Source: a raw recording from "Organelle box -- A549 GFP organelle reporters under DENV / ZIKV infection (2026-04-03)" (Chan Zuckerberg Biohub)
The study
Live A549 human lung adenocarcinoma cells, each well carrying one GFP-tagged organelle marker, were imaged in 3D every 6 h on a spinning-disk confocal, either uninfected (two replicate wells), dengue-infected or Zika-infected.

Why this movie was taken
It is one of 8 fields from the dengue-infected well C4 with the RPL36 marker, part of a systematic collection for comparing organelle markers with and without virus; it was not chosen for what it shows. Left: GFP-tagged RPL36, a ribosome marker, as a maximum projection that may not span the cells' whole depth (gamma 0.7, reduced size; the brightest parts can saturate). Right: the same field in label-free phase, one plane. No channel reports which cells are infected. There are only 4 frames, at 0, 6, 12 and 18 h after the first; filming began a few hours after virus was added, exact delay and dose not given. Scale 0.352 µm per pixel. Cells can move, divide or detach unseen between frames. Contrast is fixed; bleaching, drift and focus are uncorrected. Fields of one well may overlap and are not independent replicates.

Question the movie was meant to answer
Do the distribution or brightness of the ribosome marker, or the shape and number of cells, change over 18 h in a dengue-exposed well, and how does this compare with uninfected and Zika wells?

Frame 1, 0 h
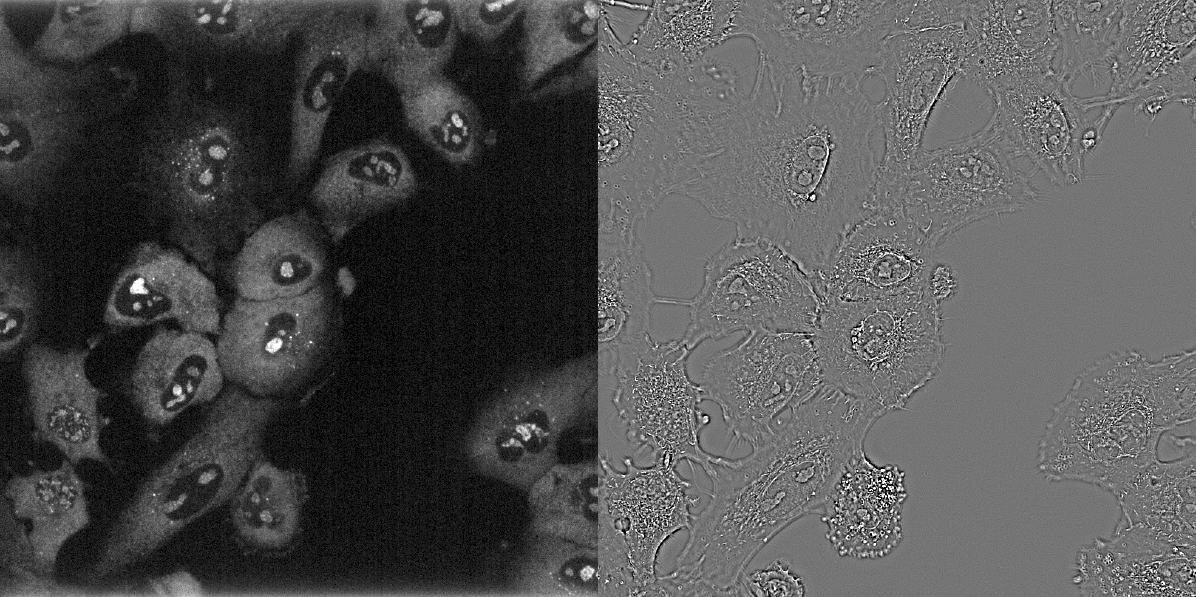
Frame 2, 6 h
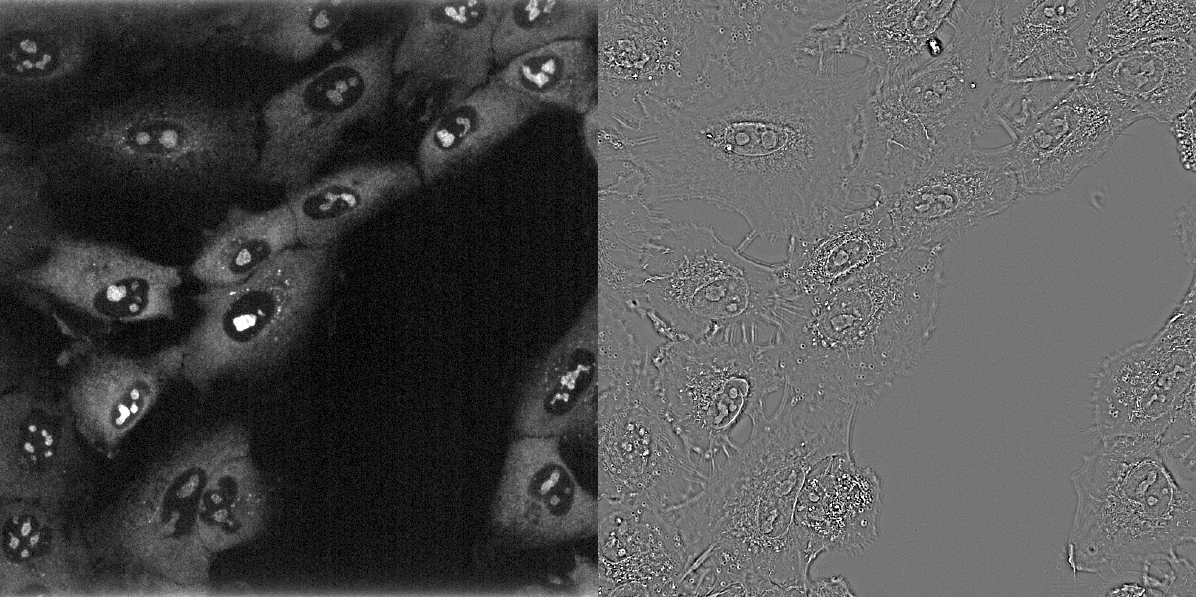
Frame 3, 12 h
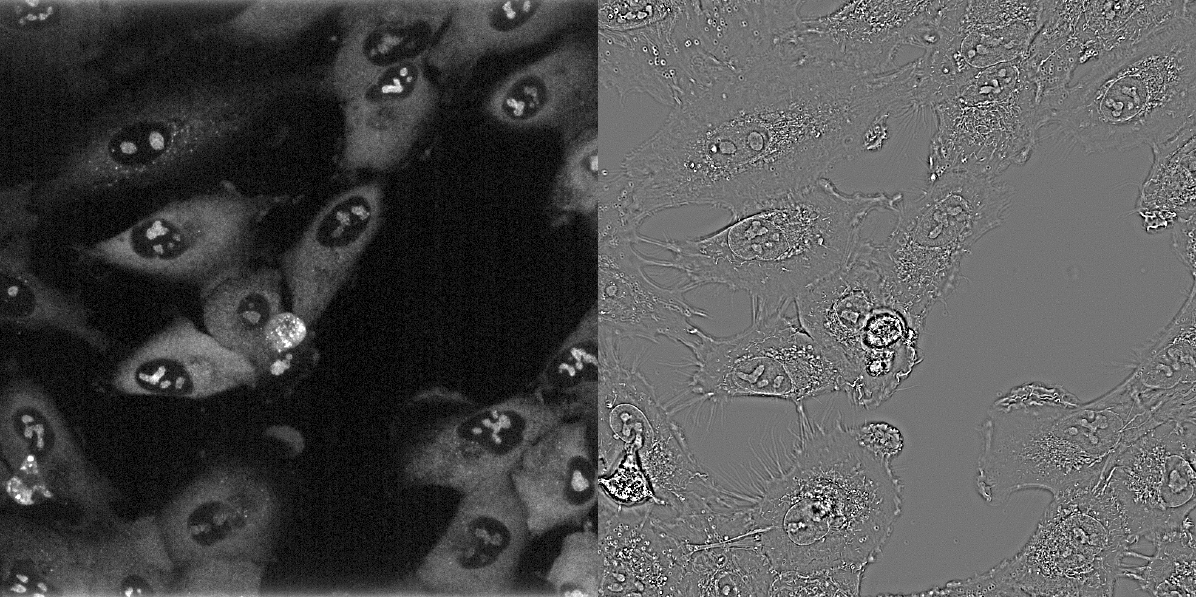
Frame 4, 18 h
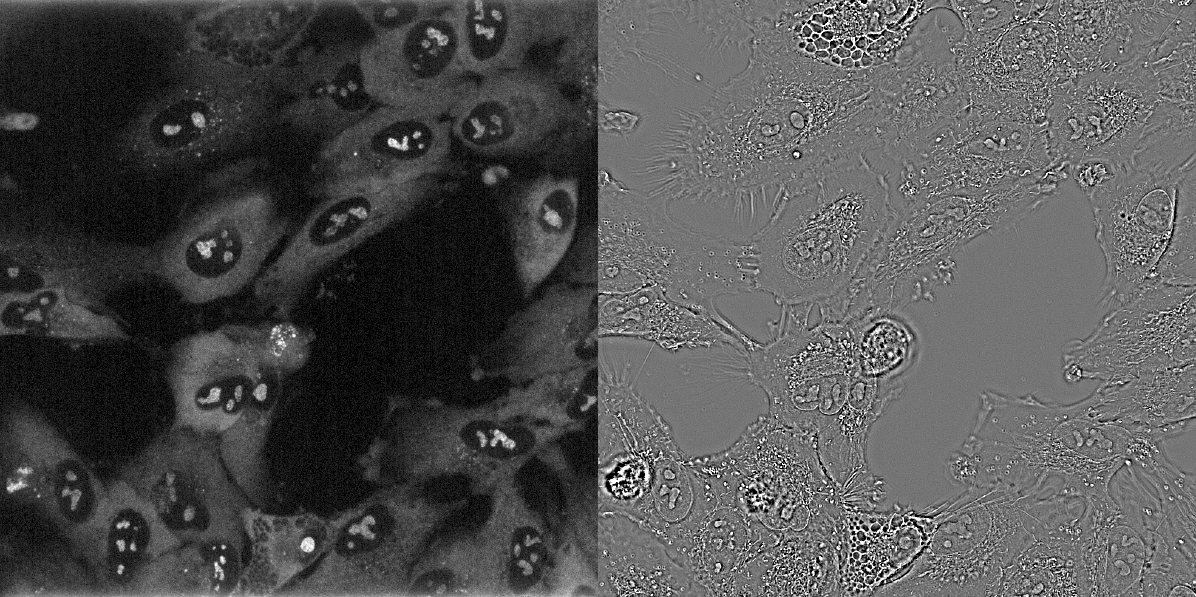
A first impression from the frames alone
Honeycomb vacuolation in separate cells, with RPL36 confined to the cytoplasm between vacuoles. At 18 h phase shows both cells packed with close-set compartments, and RPL36 is dark in the compartments and present between them. Neither state was evident at 12 h, so the vacuoles formed within about 6 h or the cells moved in. Their neighbours look normal, so the response is cell by cell, as expected if only some cells are at an advanced stage of infection. Per the earlier notes it recurs in the second dengue field and is not evident in the uninfected or Zika fields compared. ER dilation (paraptosis-like), macropinosome or endolysosome swelling, and transfer from outside the field are all open. If the membranes were rough ER, ribosome-rich rims might be expected; no clear rim is resolved here.

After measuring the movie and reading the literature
Honeycomb vacuoles fill some cells in dengue well
In two of three fields from one dengue-exposed well, five or six cells were filled or ringed with tightly packed bubbles poor in the ribosome marker, and none were seen in two uninfected fields and one Zika field; what the bubbles are, and whether those cells are infected, is untested.

What is untested comes first: no channel marks infection or the vacuole membrane, and all dengue fields come from one well. Cause and mechanism are therefore inference.

What is seen: at 18 h two cells in this field are packed with clear compartments, one cut by the top edge and one near the bottom. A second dengue field has one such cell at 12 h and three at 18 h, giving five or six cells in two of three dengue fields. None was found in the third dengue field, two uninfected fields and one Zika field. Two of three against none of three is not statistically informative. In unlabelled scoring of 72 patches, 7 of 7 honeycomb patches came from the two dengue fields, though blinding was imperfect and one vacuolated cell was not sampled.

RPL36 is lower in 36 of 45 lumens measured in four cells: 24 of 26 in this movie but only 12 of 19 in the other field. GFP and phase structure coincide above all displaced controls. The bottom cell's correlation of 0.29 nevertheless lies within what ordinary textured patches reach. "Confined" to the cytoplasm between vacuoles is too strong; "reduced in the vacuoles" is supported. In four of four cells a granular zone without vacuoles has more RPL36.

Timing: the two main-movie cells could not be traced and may have moved in. The one cell that could be followed, in DENV_8, was ordinary at 6 h, had a few beads at 12 h and was ringed by vacuoles at 18 h.

Projection cannot easily create dark holes that match an independent phase plane, but it adds light above and below lumens, can hide a thin rim, and may exaggerate the spared zone where the cell is thicker. Image reduction also limits rim detection. The lack of a rim therefore cannot separate ER dilation from endolysosomal or macropinosome swelling.

I favour a late, cell-by-cell response linked to dengue exposure (about 65%), with well-specific stress the main rival. The absence in the Zika field counts against a simple shared flavivirus effect, since Zika is known to cause ER vacuoles, but it is one field with unknown dose.

The record has no paper. The nearest paper opened reports vacuolised dengue-infected glioblastoma cells at four days. What remains new is the live timing and ribosome layout in A549 cells: a new case of a known kind. The deciding test is to score all 34 RPL36 fields and the LAMP1 and NCLN wells, then stain for viral antigen.

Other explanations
1. Endolysosome or macropinosome swelling (methuosis-like), about 40% as origin. For: large clear lumens, no resolved ribosome-rich rim, a spared central zone; A549 cells (KRAS G12S) vacuolate under Jaspine B (abstract only, PMC9267113). Against: no marker; a thin rim would not be resolved, so its absence does not exclude ER.
2. ER dilation (paraptosis-like), about 45%. For: Zika precedent, ER hypertrophy and vacuolised cells under dengue in U251. Against: no rim, no ER marker, and no such cells in the Zika field here.
3. Well-specific stress, medium, imaging damage or debris uptake unrelated to infection, about 30%. For: one dengue well, one of three fields negative, many corpse-like bodies nearby. Against: ordinary neighbours under the same light; none in the three non-dengue fields.
4. Lipid droplets, about 5%. For: round, exclude RPL36. Against: packed polygonal compartments of several µm.
5. Migration from outside: open for both main-movie cells; argued against for the tracked DENV_8 cell, with 6 h gaps.
6. Phase reconstruction or focus artefact, under 3%: GFP shows matching holes, clearly in the top cell.

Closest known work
Nearest opened: PMC10476378. Dengue 3 isolate MG-20 in U251 glioblastoma cells, fixed at 4 days: vacuolised cells and hypertrophic ER by EM; no advanced degeneration with a second isolate. Same: some cells vacuolated under dengue. Differs: cell line, fixed, later, no ribosome marker; the authors suggest apoptosis.
PMC6971992 (opened): review describing ER-derived vacuoles and paraptosis-like death with Zika (Monel et al. 2017). Monel itself (PMC5470047) was not available. Same kind; other virus, origin shown.
PMC7508361 (opened): Zika-infected human myoblasts, paraptosis-like vacuolisation. Other virus and cell.
PMC8121593 (opened): dengue exposure vacuolates blood monocytes (82.5% versus 24.1% mock, 24 h), linked to TNF-alpha. Same virus; different cell.
PMC1082913 (abstract only): vacuoles and phagosomes in dengue-exposed monocytes at 1-6 h.
PMC9267113 (abstract only): methuosis in A549 with a drug.
Left as new: live timing in A549 and the ribosome layout.

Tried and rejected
Phase-energy threshold alone: flags corpses and edges too, so patches were scored without labels; I had already seen the whole frames, so blinding was imperfect, and the tracked cell was not sampled.
GFP lumen/wall ratio: not specific on random patches.
GFP/phase correlation: clear against displacement, but overlaps textured patches elsewhere for the bottom cell.
Nucleolar rounding: nine objects or fewer, mostly small, size-biased; an isolated round nucleolus is also seen in an uninfected cell. Not claimed.
GFP-dark holes beside a nucleus in uninfected2_5 at 0 h: a few, without a phase honeycomb, so a GFP hole alone is not diagnostic.
Small ring-like granules in DENV_1 and DENV_8: not counted.
Not run: the other dengue, uninfected and Zika fields (movie limit reached), per-field cell totals, organelle markers, viral antigen, raw z-stacks.

